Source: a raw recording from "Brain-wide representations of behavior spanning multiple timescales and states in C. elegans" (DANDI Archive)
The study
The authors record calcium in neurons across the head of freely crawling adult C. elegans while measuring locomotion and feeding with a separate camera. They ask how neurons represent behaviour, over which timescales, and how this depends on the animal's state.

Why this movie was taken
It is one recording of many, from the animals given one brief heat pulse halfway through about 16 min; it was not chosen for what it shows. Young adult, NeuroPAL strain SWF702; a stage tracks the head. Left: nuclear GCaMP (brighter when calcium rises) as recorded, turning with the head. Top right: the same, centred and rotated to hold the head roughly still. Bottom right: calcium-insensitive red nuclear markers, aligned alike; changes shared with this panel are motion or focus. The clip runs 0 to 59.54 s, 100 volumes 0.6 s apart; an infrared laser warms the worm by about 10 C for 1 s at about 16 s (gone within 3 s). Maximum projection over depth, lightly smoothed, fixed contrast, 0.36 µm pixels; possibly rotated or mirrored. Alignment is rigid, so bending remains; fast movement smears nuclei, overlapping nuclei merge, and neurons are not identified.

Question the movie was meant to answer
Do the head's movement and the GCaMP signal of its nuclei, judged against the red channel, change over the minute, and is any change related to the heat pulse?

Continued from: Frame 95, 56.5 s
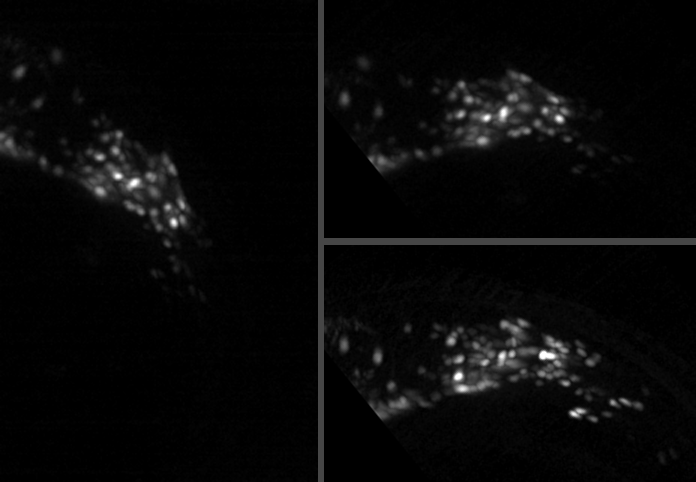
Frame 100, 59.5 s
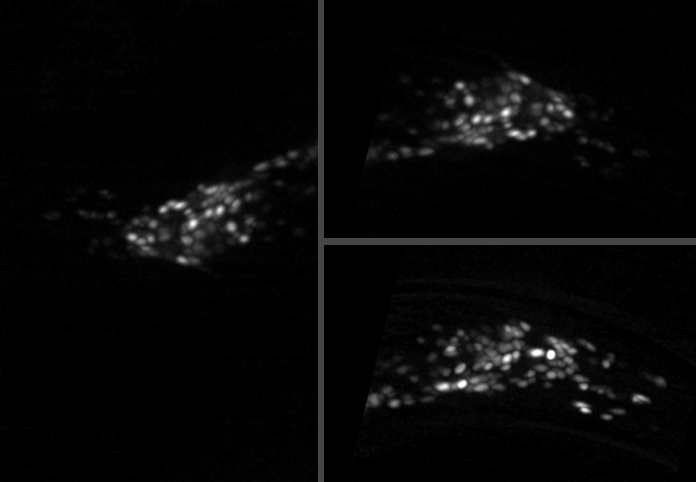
The worm stops backing and ends the minute with another ventral turn while moving forward. The behaviour recording closes the short reversal at 57.1 s, when the ganglia jump about 14 µm noseward and the ventral row sweeps sideways in both channels, then shows forward crawling. The head rotates about 125 degrees ventrally, fastest until about 58.3 s and slowing afterward. The turn follows the ventral curve of neck and nose, whereas the backing turns opposed the neck bend. Ventral muscles probably keep this curve contracted.

The GCaMP cell behind the nerve-ring gap stays bright, but the other reversal-associated cells show no clear group return. A few nuclei at the ventral edge near the gap become prominent from 57.7 s without a similar red increase, as they did in the ventral turns near 12, 31 and 51 s, perhaps reflecting ventral head motor neurons such as SMDV or turning-associated neurons such as RIV, which are active in turns in other work (PMC7014571, PMC10617738). The dorsal-edge cells and their process brighten again.

The reversal at 16.8 s began with the heat and is plausibly heat-evoked; the later bouts and turns need not be, since spontaneous reversals and bends preceded the pulse.

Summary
Sensory neurons and interneurons in the worm's head set the balance between forward and backward crawling, while head motor neurons bend the nose and neck; nuclear GCaMP reports their calcium. The worm was already reversing at 0 to 3.0 s and again briefly at 10.2 to 11.4 s, as logged by the behaviour camera, with forward crawling and a deep ventral bend (13.8 s) around them. Dorsal-edge cells brightened during that forward crawling. At 16.8 s, just after heating began, the head jerked about 30 µm tailward and GCaMP dimmed broadly, mostly from warmth. The worm then backed up until 28.3 s and stopped feeding. Roughly three nuclei brightened from about 19.8 s, stayed bright through opposite neck bends and faded after the reversal ended. After forward crawling, a second long reversal ran from 35.5 to 48.1 s; the same group brightened again, four standing out by 43.9 s, and a dorsal bend travelled headward (46.3 to 47.5 s). A ventral turn followed as most of these cells faded (51 to 53 s). A short reversal (53.5 to 57.1 s) brought no clear group rise, and another ventral turn ended the minute.

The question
The movie answers partly. Head movement and GCaMP clearly change: several nuclei brighten from about 20 to 28.3 s and 38.5 to 49.9 s without matching red changes (compare 33.7, 47.5 and 59.5 s). The reversal at 16.8 s starts within about a second of the pulse, another pulsed worm began backing at 16.9 s, and worms in other work react to infrared heat by stopping or backing up (PMC5189946), so it is probably heat-evoked. Pumping falls from about 1.9 per second to zero from 18 s in the behaviour recording, a lasting change that follows the pulse. Causation is not shown by one pulse: the worm reversed spontaneously beforehand, and an equally long bout came about 20 s later with a stronger group response. The bright group follows long reversals rather than heat itself. Dimming at 16.8 s could hide fast neural responses.

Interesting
1. The bright cells rise together about 3 s into each long reversal but not clearly in the reversal of 53.5 to 57.1 s, though its speed was similar. The cell behind the nerve-ring gap declines more slowly than the rest and is still bright at 59.5 s. The group may mark sustained backing, or its nuclear signal may be too slow for brief bouts. Confidence: moderate. Test: NeuroPAL identification with tracked traces, sorted by reversal length.

2. The dorsal-edge cells brighten in forward crawling (10.2, 34.3, 52.9 s) and dim in reversals (24.1, 45.7 s), with steady red markers. RID behaves this way in other work (PMC5120884). Nuclei at the ventral edge beside the gap are bright in ventral turns near 12, 31, 51 and 59 s and dim in long reversals, though not scaling closely with turning speed. Confidence: moderate for the pattern, low for identities. Test: identify the cells, correlate with velocity and head curvature, then silence them.

3. A dorsal-flank cell far behind the ganglia is faint at 16.2 and 19.2 s, several times brighter at 24.7 to 25.3 s, and fades over the following 20 s or more, with no red change and no rise in the second long reversal. A second pulsed worm shows a similar transient starting near 24 s, but a third does not, and an unstimulated worm shows shorter ones, so heat is only one possible cause. Confidence: high that it brightened, low for heat. Test: compare many pulsed and sham-pulsed worms.

